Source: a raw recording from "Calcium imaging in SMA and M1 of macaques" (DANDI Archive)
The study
The authors image projection neurons in deep layers of the supplementary motor area (SMA) and primary motor cortex (M1) of four rhesus macaques, at rest or during arm reaching. They compare activity between conditions and test for synchrony between cells and for repeating sequences.

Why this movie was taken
It is one of many recordings in that collection, here from M1 of awake male macaque U, 4 years old, at rest with no task or stimulus. An AAV delivered GCaMP6f, mainly to projection neurons; it brightens as calcium rises with firing. A head-mounted one-photon miniscope imaged through an implanted gradient-index lens. Left: raw fluorescence, mostly out-of-focus glow. Right: the same field as local dF/F above each pixel's 25th percentile, with diffuse background removed, from 0 (black) to +2.6% (white). Active neurons should appear there as bright spots; fine speckle is noise, and tissue movement can outline blood vessels or steady spots. The clip lasts 29.8 s in 150 frames, 0.2 s apart, each averaging two raw frames, with pixels binned 4x4. It is a late excerpt of a longer recording, placed around one randomly chosen entry in the authors' event table, not picked for its appearance. Motion and bleaching are uncorrected; the scale is not recorded and orientation may be rotated or mirrored.

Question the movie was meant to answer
Which neurons in the field, if any, show calcium changes at rest, when, and do any change together?

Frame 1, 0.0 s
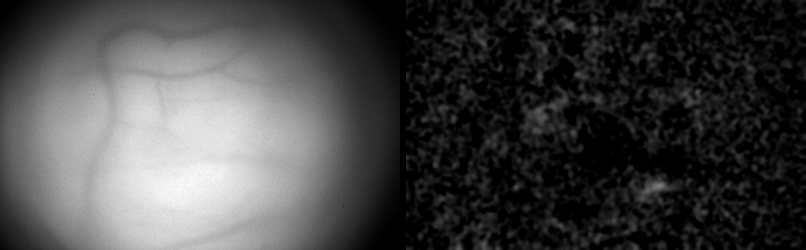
The projection neurons here are deep-layer M1 pyramidal cells, whose axons carry motor output toward targets such as the striatum, brainstem and spinal cord. When such a cell fires, voltage-gated channels admit calcium, GCaMP6f binds it and brightens, then dims over roughly a second or less as pumps and buffers clear the calcium, so bursts register far better than single spikes. Recurrent excitation, inhibition and thalamic input keep motor cortex active without movement. The recording asks which cells fire in this resting animal, and whether they do so together.

At the start most of the field is quiet, with only speckle above baseline. The best candidate for activity is one compact patch between a fine vessel branch and the larger vessel below it, at about half the display range, or just over 1% dF/F. A real somatic transient could look this small because out-of-focus GCaMP glow inflates the baseline. A weaker, more diffuse patch lies between the long vessel and a small side branch, and may be neuropil or a deeper, blurred cell. The suppressed zone between the two patches follows no single cell outline, so I would not read it as inhibition. One frame cannot show whether either patch is rising or decaying, or exclude tissue displacement near vessels.

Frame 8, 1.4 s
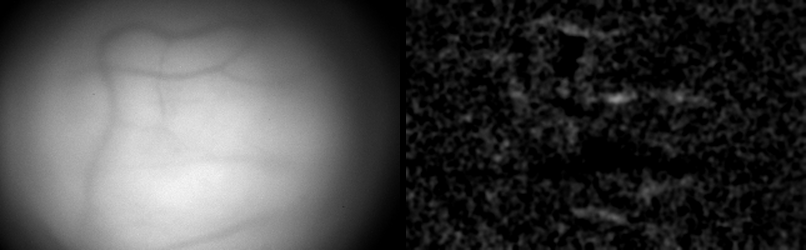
Blood moving through small vessels probably explains most of this interval, because the vessel pattern itself stays still to within a fraction of a vessel width. A streak on the faint cross-branch beneath the upper vessels appears by 0.2 s and slides along the branch, and a second starts near 1.0 s and stands out as a compact bright spot by 1.4 s. Stretches of plasma with few red cells would do this, since less haemoglobin lets more GCaMP glow escape.

Red cells also refill the fine vessel between the two upper arcs, which darkens along its whole length by 0.8 s. A short dark piece seen midway along it at 0.4 s moves toward the upper arc, so the red cells there are probably travelling in that direction. The broad dark band farther down likewise runs along a vessel.

The compact patch from 0.0 s is less easily assigned. It falls to about half by 0.8 s and a third by 1.4 s, much as GCaMP6f does after a burst, while its brightest point slides a little along a faint curved vessel. Its onset was missed, so a neuron and a passing gap both remain possible. Nothing here establishes synchronous firing.

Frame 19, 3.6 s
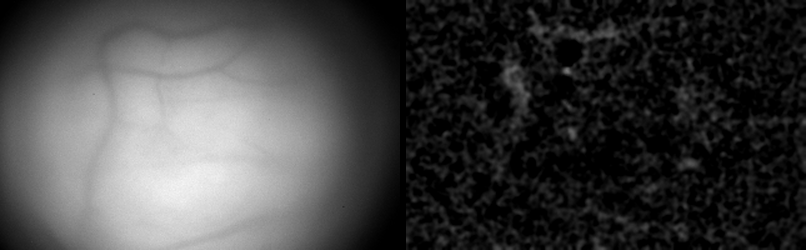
Blood moving through small vessels explains this interval better than neuronal firing. The compact spot on the cross-branch at 1.4 s lies farther along the same line at 1.8 s and farther again at 2.2 s, then is lost, and a third, fainter streak starts near 2.4 s. A firing soma brightens and decays in place, whereas a gap between red cells absorbs less light and would carry a bright patch downstream.

In the fine vessel between the upper arcs, a file of red cells probably keeps moving toward the upper arc. It darkens the vessel until about 3.2 s; then a narrow pale gap crosses the lower arc and stands just above it by 3.6 s, following the dark cells upward.

Near the oblique fine branch, a patch flashes at 1.8 and again at 2.2 s, returns at 2.8 s, and lies farther along at 3.6 s. Repeated plasma gaps fit; a bursting neuron is less likely because the position shifts.

The broad dark band has largely broken up by 3.6 s, while signal strengthens along the long vessel, suggesting slower changes in red-cell content. No neurons demonstrably fire together.

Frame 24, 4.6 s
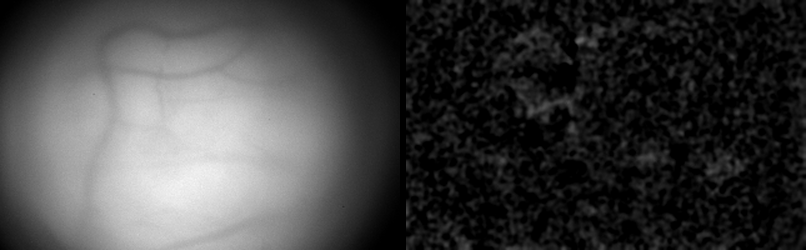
Blood flow remains the likelier cause of these signals, and no neuron yet shows a convincing calcium transient. The strongest signal is a narrow streak that appears abruptly at 4.2 s along the oblique fine branch, just beyond a faint crescent seen at 4.0 s. By 4.4 s it is dimmer, broader and farther along the same line; at 4.6 s a weak patch lies farther still. A stretch of vessel with fewer red cells passing through would look like this, because less haemoglobin absorbs the GCaMP glow. An active dendrite could also be elongated, but its signal should fade in place. The patch at 3.6 s sat on this same path, which supports repeated passage.

In the fine vessel between the upper arcs, the pale gap climbs toward the upper arc while red cells enter behind it from the lower arc, but the whole file slows markedly. Signal tracing the upper vessel bend at 3.8 s fits a change in red-cell content. A patch beside the long vessel strengthens by 4.4 s, then becomes a line near its small side branch, so its overlap with the streak is not evidence of synchronous firing.

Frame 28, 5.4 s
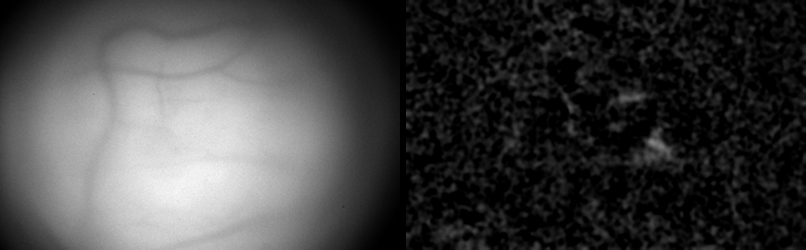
A gap between red cells, probably plasma-rich, seems to pass down a capillary-sized vessel, the clearest example so far of blood flow imitating a calcium signal. A short streak appears at 4.8 s where the fine connecting vessel meets the cross-branch, then lies farther along that branch at 5.0, 5.2 and 5.4 s, advancing by fairly similar steps and weakening by the end. A neuron's soma would brighten and decay in place, and dendritic spikes travel far faster than this. The line seen at 4.6 s beside the long vessel falls on the same space-time path, so it is probably the same gap upstream, coming from the long vessel's side branch.

The fine vessel between the upper arcs behaves quite differently: its file of red cells, until now moving toward the upper arc, has almost stopped by 5.4 s. A thin line along the connecting vessel below it probably reflects the same sluggish column.

At 5.4 s a compact patch flares just above the lower vessel, after a diffuse band along that vessel at 5.0 s had mostly faded. It could be a neuron starting a transient, but its edge by the vessel and single-frame onset leave flow equally possible. Persistence in place would favour a neuron. Synchrony remains unshown.

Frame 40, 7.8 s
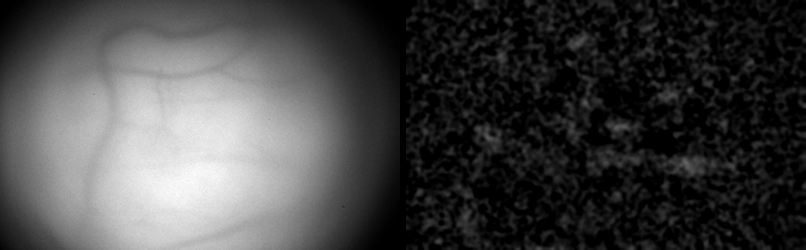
Red cells seem to be passing unevenly through the small vessels, and the faint cross-branch supplies the best evidence because the pattern repeats. The streak seen there at 5.4 s lies farther along at 5.8 s and fades beyond that by 6.2 s. A second streak appears near the branch's start at 7.0 s, advances by 7.4 s, and a weaker patch sits farther along at 7.8 s, about two seconds behind the first. Successive plasma-rich gaps would explain the shared route and pace; neurons firing in sequence along a vessel is much less likely.

Flow in the fine vessel between the upper arcs reverses. The red cells that had moved toward the upper arc stop near 5.5 s, and by 6.4 s a small dark piece, probably one cell or a short cluster, starts back toward the lower arc at a slow creep.

The compact patch above the lower vessel fails the test of persisting in place. By 5.8 s it gives way to a long band that follows the vessel, uneven through 7.0 s. An oblique streak flashes above the vessel at 7.6 s, and by 7.8 s the brightness lies downstream along it. Reduced red-cell content probably causes this. Patches near the long vessel also change position, so no neuronal transient or synchrony is established.

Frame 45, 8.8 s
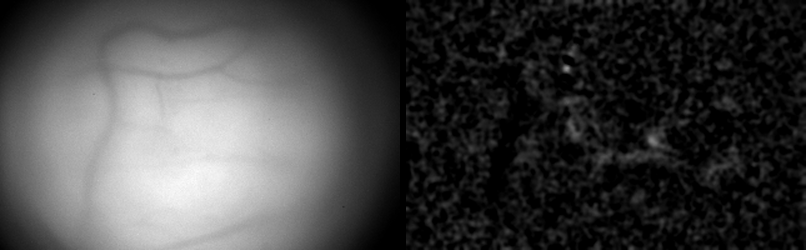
Red-cell-poor stretches of blood probably travel along the lower vessel in quick succession. The bright end of the band at 7.8 s lies farther downstream at 8.0 s. A new patch appears just above the vessel at 8.2 s, joins it as a streak at 8.4 s, moves along at 8.6 s and is faint farther on by 8.8 s, when another compact patch stands where the second began.

That return within 0.6 s could suggest a neuron firing twice, but the first patch leaves along the vessel rather than decaying in place. The repeated flashes trace an oblique branch that joins the lower vessel, and this probably delivers the gaps. The cross-branch patch also keeps advancing until about 8.4 s.

Between the two upper arcs, a small dark piece with bright gaps on both sides stands out in the fine vessel at 8.8 s. It probably is a red cell, or a few, creeping toward the lower arc, so neither bright spot needs to be a neuron. No neuronal transient or synchrony is established.

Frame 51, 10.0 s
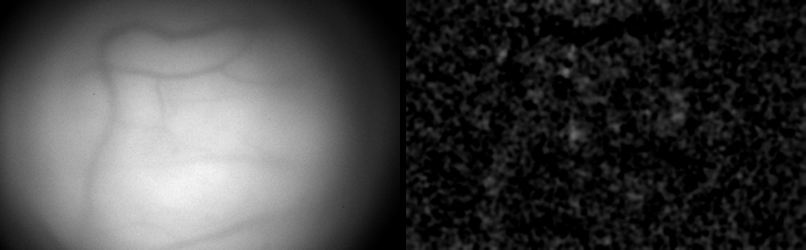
Blood again accounts for most of the change, and now a red-cell-rich stretch probably shows as well as gaps. The dark band beside the long vessel at 8.8 s shifts toward the bend, rounds it by 9.4 s, and lies along the upper arc by 10.0 s, reaching successive points of that route over about one and a half seconds. Extra haemoglobin carried along would absorb GCaMP glow in that order, and the vessels themselves do not shift.

On the cross-branch, a third faint patch advances from about 9.0 to 10.0 s, again roughly two seconds behind the last. Breathing or slow vessel-tone changes might pace this, but neither was measured. Above the lower vessel, patches recur at 9.2 and 9.6 s on the oblique branch.

The small dark piece in the fine vessel between the upper arcs, with its bright neighbours, has crept closer to the lower arc since 8.8 s, so those spots belong to slow blood. A weak spot near the connecting vessel's lower end is brighter at 10.0 s and is a possible neuron. But it has been raised for many seconds without a clear rise and fall, and it lies on a vessel, so synchrony remains unshown.

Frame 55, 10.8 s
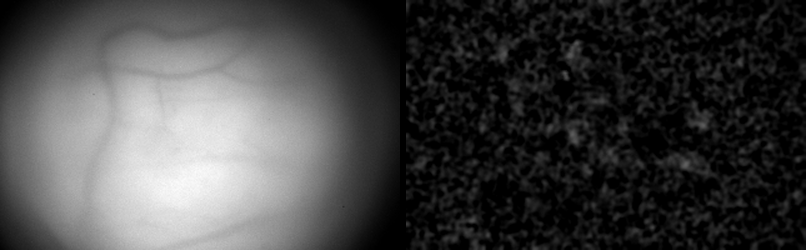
Uneven red-cell flow still explains the clearest change. A compact patch above the lower vessel appears at 10.2 s and is lost at 10.4 s. A streak then starts at the same site at 10.6 s and lies downstream, broader, by 10.8 s, leaving its former site dark. A neuron firing twice would not shift its signal along a vessel, whereas plasma-rich gaps entering 0.4 s apart would, as before. The third cross-branch patch also advances, though it is diffuse and hard to follow at 10.2 s.

The red-cell-rich band on the upper arc has dispersed or moved on by 10.4 s.

In the fine vessel between the upper arcs, the small dark piece nears the lower arc and its bright neighbours move with it. The vessel behind it grows pale, as if few red cells follow.

The candidate near the connecting vessel's lower end weakens at 10.2 s, is nearly lost at 10.4 s, and returns more dimly by 10.6 s. These flickers are close to noise on a signal that stays raised, so they do not show two bursts. Synchrony is not supported.

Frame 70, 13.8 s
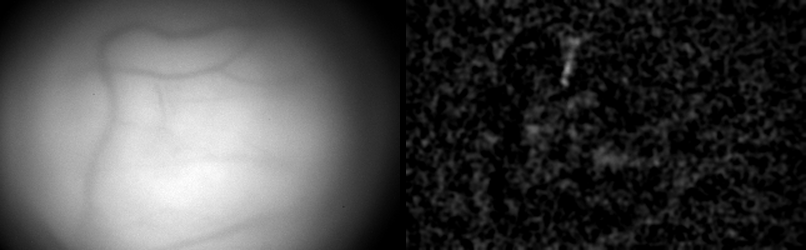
The fine vessel between the two upper arcs is probably emptying of red cells as its slow column creeps away from the upper arc. By 11.2 s the pale gaps there have merged into a streak with a compact end near the lower arc, and through 13.8 s it brightens. Few red cells enter behind the retreating ones, so less haemoglobin absorbs the GCaMP glow. This differs from the cross-branch, where gaps pass in about a second. A soma with its dendrite could look similar and is the main neuronal alternative, but the streak fills the vessel's earlier outline and shows no clear rise and decay.

The lower vessel also carries a lasting band from 11.8 to 13.2 s, shorter by 13.8 s, so its red-cell content or calibre may have shifted. The upper bend brightens briefly, then the bend and long vessel are dark by 13.8 s, probably as denser blood passes.

The candidate near the connecting vessel's lower end is visible at 12.4 and 13.2 s. The faint bright and dark marks in that vessel are drifting slowly away from the arcs, like the column above, so it is more likely blood than a neuron.

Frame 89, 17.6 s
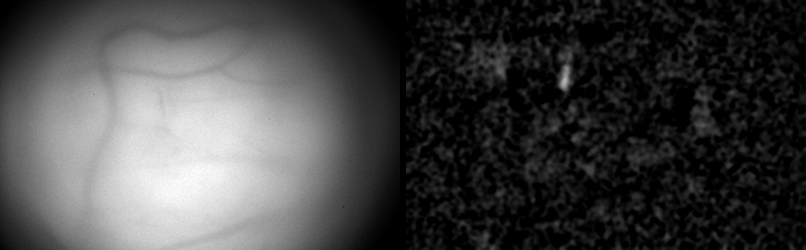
The fine vessel's upper stretch has probably emptied of red cells, and the trailing end of its slow column has now passed the lower arc. The streak between the arcs dims relative to its lower end, and by 17.6 s the brightness is concentrated just beyond the lower arc, at the top of the connecting vessel, where the vessel has turned pale. A soma could be bright there with a fading dendrite, but GCaMP6f would need continued firing to stay high for over six seconds, and the bright end advances along the vessel. Narrowing alone would not explain that advance.

On the cross-branch, a line at 14.4 s, reaching back toward the long vessel's side branch, lies farther along at 15.0 s and spreads into a diffuse patch by 15.6 s. Another patch appears nearer the start at 16.4 s and reaches farther by 17.6 s. This pass follows by about 1.5 s, so the earlier two-second spacing is not fixed.

The weak candidate near the connecting vessel's lower end slides farther along that vessel and is fading by 17.6 s, which further disfavours a neuron.

Signal along the lowermost vessel at 15.6 to 16.4 s, nearly gone by 17.0 s, fits altered flow. No clear neuronal transient or synchrony appears.

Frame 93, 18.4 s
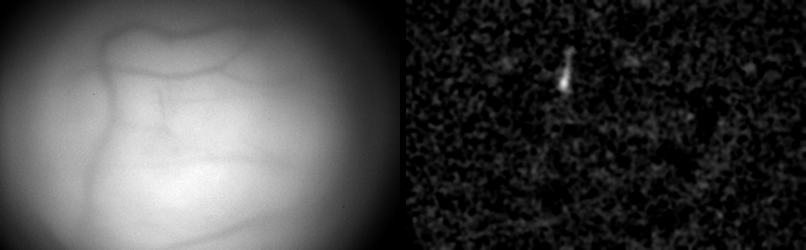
A nearly stalled capillary still best explains the one strong signal, which lies at the top of the connecting vessel just beyond the lower arc. Its compact end brightens a little as red cells draw slowly away, while a thin tail back across the arc comes and goes. That soma-like end keeps a firing neuron possible, but nearly seven seconds without a clear decay would require sustained firing.

Elsewhere, blood probably keeps moving at normal pace. On the cross-branch, the diffuse patch drifts onward and fades, and a dark zone follows it in the same direction, as if a red-cell-rich stretch came behind a gap. A patch above the lower vessel flashes at 18.0 s and is much weaker and farther downstream at 18.2 s.

Beside the long vessel near its bend, a diffuse glow becomes compact at 17.8 s, at about 1.5%, and is almost gone by 18.2 s. A brief GCaMP6f transient could do this, but its vessel-edge position makes altered filling as likely. Synchrony remains unshown.

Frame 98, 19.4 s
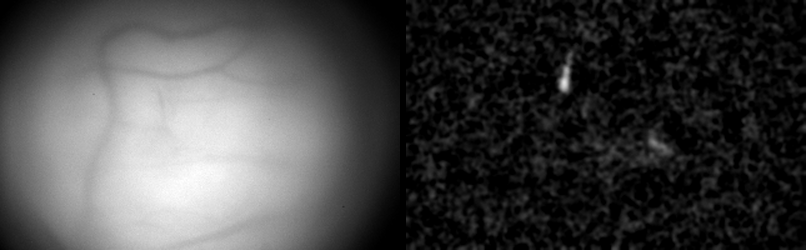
Red-cell-poor blood has probably entered again just above the lower vessel, after about a second in which that region stayed quiet. A bent patch appears there abruptly at 19.4 s, with one short limb angling down and a longer one running obliquely toward the vessel. That shape would suit a gap turning out of the oblique branch, and earlier flashes in this area moved off downstream. A neuron with a proximal dendrite could look the same in a single frame; decay in place over the next few frames would favour firing, while displacement along the vessel would favour blood.

At the top of the connecting vessel, the bright segment stays bright at its lower end while the thin tail fluctuates. Over a single second its creep is barely visible, so a nearly stalled column with few red cells behind it still fits best. The dark zone near the cross-branch's far end breaks up by about 19.0 s, as if the red-cell-rich stretch has passed. The new patch has no matching rise elsewhere, so synchrony remains unshown.

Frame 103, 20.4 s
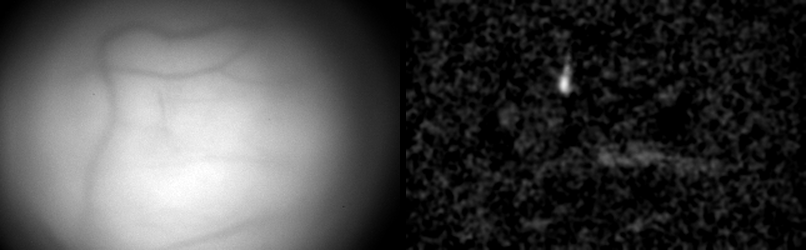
Plasma-rich gaps turning into the lower vessel now explain the bent patch from 19.4 s better than a neuron with a dendrite, because the signal moves along the vessel instead of decaying in place. By 19.6 s its original site is dark and the brightest end of a new band lies downstream. A faint spot farther on at 19.8 s may be the same gap leaving. A second patch appears at the original site at 20.0 s, merges with the band slightly downstream by 20.2 s, and is spread out by 20.4 s. The dark zone then just above the entry site could be red-cell-rich blood approaching through the oblique branch. The 0.6 s return matches the pair at 8.2 and 8.8 s, but the flashes are irregular overall, so a fixed pacemaker such as the heartbeat is only a guess.

Upstream, the vessel's diffuse band fluctuates but persists, suggesting lower red-cell content. The top of the connecting vessel stays bright, and a faint patch near the long vessel is too weak to call firing. Synchrony remains unshown.

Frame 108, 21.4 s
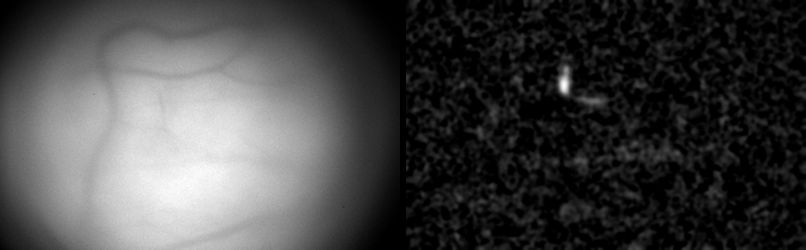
Another plasma-rich gap has probably entered the cross-branch, and its route strengthens the case for blood. A faint line appears at 21.2 s beside the lower end of the bright vessel segment, then lies farther along the branch and brighter at 21.4 s. Just before, a diffuse patch near the long vessel moved toward the connecting vessel from 20.4 to 21.0 s, with a dark, perhaps red-cell-rich, zone beside it. The patch and the line fall on one continuous path at a steady pace, so gaps probably reach the cross-branch from the long vessel's side branch. The faint patch there at 20.4 s is therefore unlikely to be a neuron.

The bright segment has lasted ten seconds, and its lower end has crept a little farther down the connecting vessel, many times more slowly than the gap beside it. The cross-branch line starting there could be mistaken for a dendrite leaving a soma, but it advances along the known vessel path. The lower-vessel band spreads and fades without a new entry patch. Synchrony remains unshown.

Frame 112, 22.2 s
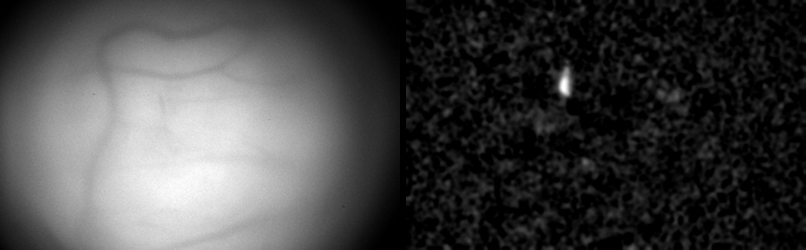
A plasma-rich gap seems to travel the length of the cross-branch. The line at 21.4 s detaches from beside the bright fine vessel, lies farther along at 21.6 and 21.8 s, and is a faint, spread patch near the far end by 22.2 s. A dark zone opens behind it, as when red-cell-rich blood probably followed an earlier gap. A dendrite would not leave its soma this way, so that alternative for the line weakens further.

A diffuse patch between the long and connecting vessels shifts toward the connecting vessel from 22.0 to 22.2 s, much as one did before this pass. If it is the next gap, a cross-branch streak should follow within about a second.

The bright segment changes little in this second, as expected of a nearly stalled column. A weak spot where the connecting vessel runs into the lower vessel lasts from 21.6 s and is faint by 22.2 s. It lies farther down than the earlier candidate in the connecting vessel, on a vessel junction and near noise. Neither firing nor synchrony is established.

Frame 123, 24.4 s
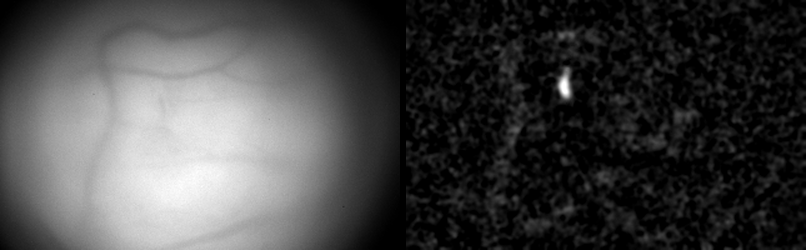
Slow shifts in red-cell content, rather than firing, probably explain most of this interval. Signal brightens along the upper arc at 23.0 to 23.2 s, then beside the lower long vessel at 23.6 s. It reaches farther up that vessel at 24.0 s and traces much of it toward the bend by 24.4 s. Red-cell-poor blood moving up the long vessel fits, in the direction inferred for the red-cell-rich band near 10 s, and the vessels themselves stay still. The earlier arc signal would then be a separate, weaker change.

The cross-branch streak I expected is faint but present: a short line near the branch's start at 22.6 s lies farther along at 22.8 and 23.0 s, then is lost. Another diffuse patch drifts along a second fine vessel below it, from about 23.2 to 24.2 s. Both fit passing gaps better than firing.

The bright segment has lasted about thirteen seconds without decay, and its lower end keeps creeping down the connecting vessel. A firing soma would not advance along a vessel. Neither firing nor synchrony is established.

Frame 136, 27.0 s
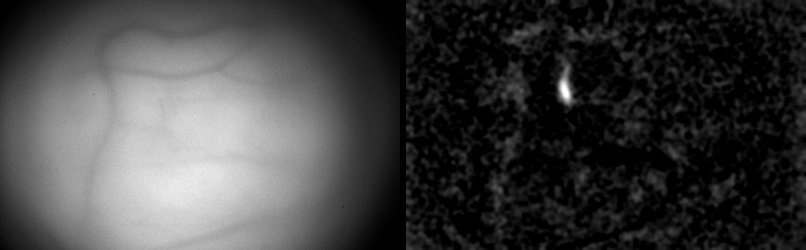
Red-cell-poor blood probably runs up the long vessel and around its bend, once clearly and perhaps twice. The glow that lined the long vessel at 24.4 s reaches the bend by 24.8 s, spreads along the upper arc by 25.2 s, and is concentrated farther along it at 25.6 s. The long vessel brightens again by 26.2 s, followed by the bend region at 26.6 s and the arc at 27.0 s, but this second pass is more diffuse. The order matches the route of the red-cell-rich band near 10 s.

The bright segment has lasted about sixteen seconds while its lower end crept on toward the cross-branch. From 25.2 to 26.2 s a faint thread links it to the upper arc along the fine vessel, which favours a plasma-filled vessel over a soma.

Just above the lower vessel, a streak at 25.2 s fades by 25.6 s and a smaller patch flashes at 26.8 s, both on the oblique branch. The vessel itself darkens, perhaps with red-cell-rich blood. Neither firing nor neuronal synchrony is established.

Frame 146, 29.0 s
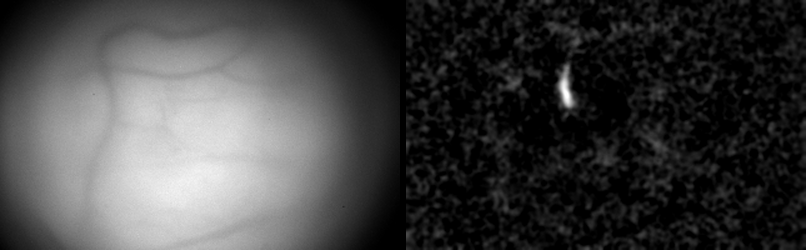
A red-cell-poor stretch of blood may divide where the small side branch leaves the long vessel. The long vessel brightens by 27.4 s, and by 27.6 s one patch lies near that junction. A faint band reaches toward the connecting vessel at 28.0 s, a short line starts the cross-branch at 28.4 s, and a weak patch lies farther along at 28.6 s, with a clearer dark zone behind by 29.0 s. Another part seems to continue round the bend, with the upper arc brightest at 28.4 s. Each step is faint.

A second patch, higher on the long vessel where the lower arc leaves, stays in place through about 28.6 s, strongest near 28.0 s at about 1%. It is a possible neuron, but it rises and fades slowly at a vessel edge.

On the oblique branch, a bright patch at 27.8 s lies farther along at 28.0 and 28.2 s, another gap entering the lower vessel.

The bright segment has lasted about eighteen seconds and lengthens downward as the red cells ahead of it creep away, which favours a nearly stalled, plasma-filled capillary over a soma. The dark stretch above the lower vessel clears by 28.4 s. Synchrony remains unshown.

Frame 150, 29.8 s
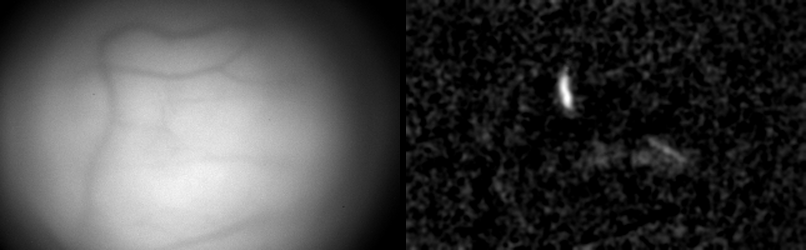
Another plasma-rich gap has probably entered just above the lower vessel as the clip ends. A diffuse band lines that vessel by 29.4 s, patches gather along it at 29.6 s, and a sharp oblique streak stands out at 29.8 s, angled toward the vessel like the long limb of the bent patch at 19.4 s. A dendrite could be this thin, but earlier signals here moved downstream. No later frame can test this one.

The bright segment now fills the top of the connecting vessel from just beyond the lower arc almost to the cross-branch. Its lower end has advanced steadily since about 17 s, some sixty times more slowly than gaps move on the cross-branch. That creep, behind red cells still dark in the vessel ahead, identifies a nearly stalled column better than a soma does, and narrowing alone would not produce it. What holds the flow back is not shown.

Across the clip, blood flow could explain nearly all the clear signals, and the tissue barely shifts. No neuron shows a convincing transient, and synchrony remains unshown, which does not mean the cells were silent.

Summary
Deep-layer M1 pyramidal neurons carry motor output, and firing admits calcium that brightens their GCaMP6f. Their diffuse glow also backlights overlying vessels, where haemoglobin absorbs light. Passing blood can therefore change fluorescence without any change in firing, as GFP controls in mouse cortex show (PMC12119086). That probably explains most of this movie; the tissue itself barely shifts.

Bright streaks moved along small vessels, as plasma-rich gaps between red cells would. They passed along the cross-branch (three times from 0.2 to about 3.5 s, then 4.8 to 10.8 s, 14.4 to 17.6 s, 21.2 to 22.2 s, and faintly later), each crossing in about a second. Others flashed on an oblique branch and ran into the lower vessel (1.8 to 5.4 s, 7.6 to 10.8 s, 18.0 to 20.4 s, 25.2 to 29.8 s). A red-cell-rich band ran up the long vessel, round its bend and along the upper arc from about 8.4 to 10 s, and a red-cell-poor stretch took that route from 23.6 to 25.6 s.

The fine vessel that leaves the upper arc, crosses the lower arc and becomes the connecting vessel behaved differently. Its red cells moved toward the upper arc until about 5 s, stopped, reversed, and then crept the other way to the end. Few followed, so the vessel turned pale behind them: the streak of 11.2 to 17 s, then the bright segment beyond the lower arc.

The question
The movie answers this only partly. No neuron shows a convincing calcium transient, so I cannot name an active cell or its firing times, and no cells demonstrably change together. The best remaining candidate is the patch at 0.0 s, which halved in about 0.8 s, as GCaMP6f might, but its onset was missed and it lies by a faint vessel. Brief or slow patches at the long vessel's edge (17.8 s, and 26.4 to 28.6 s) are weaker candidates. The spot near the connecting vessel's lower end (10.0 to 13.2 s) drifts with the slow blood and is probably not a neuron. Nor is the bright segment, which advances along a vessel.

In another recording from this animal, during reaching, with what looks like the same vessels, round patches of 1 to 1.4% held their place for several seconds and then faded. No clear patch of that kind appears here. Small, deep or blurred transients could still be missed, so this is not evidence of silence.

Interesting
First, the fine vessel is probably a nearly stalled capillary. From 17 s its pale end advanced about sixty times more slowly than gaps on the cross-branch. I am fairly confident of slow, reversing flow; the cause is unknown. Slow single-file red cells, or plasma flowing past trapped ones, are described as partial capillary obstruction (PMC13681361), and most stalls timed in mouse cortex lasted under 8 s (PMC10495839). A white cell, a constriction or balanced pressure at its two ends could each be responsible. Labelled plasma and blood cells under two-photon imaging would separate these.

Second, gaps on the cross-branch came at irregular intervals, from about 0.8 s to several seconds. Unequal sharing of red cells at branches makes capillary haematocrit uneven in flow simulations (PMC6750893) and could be enough. Flashes on the oblique branch showed no lock to the fast ripple in whole-field brightness, whose origin is unknown. Faster imaging with pulse and respiration recordings would test pacing.

Third, vascular signals might enter the event table as neuronal events or sequences, because gaps passing along a vessel light successive points in order. The resemblance is clear; actual contamination is unknown. Comparing the authors' cell outlines with vessel maps, and adding a calcium-independent fluorophore in a similar emission band, would test this.

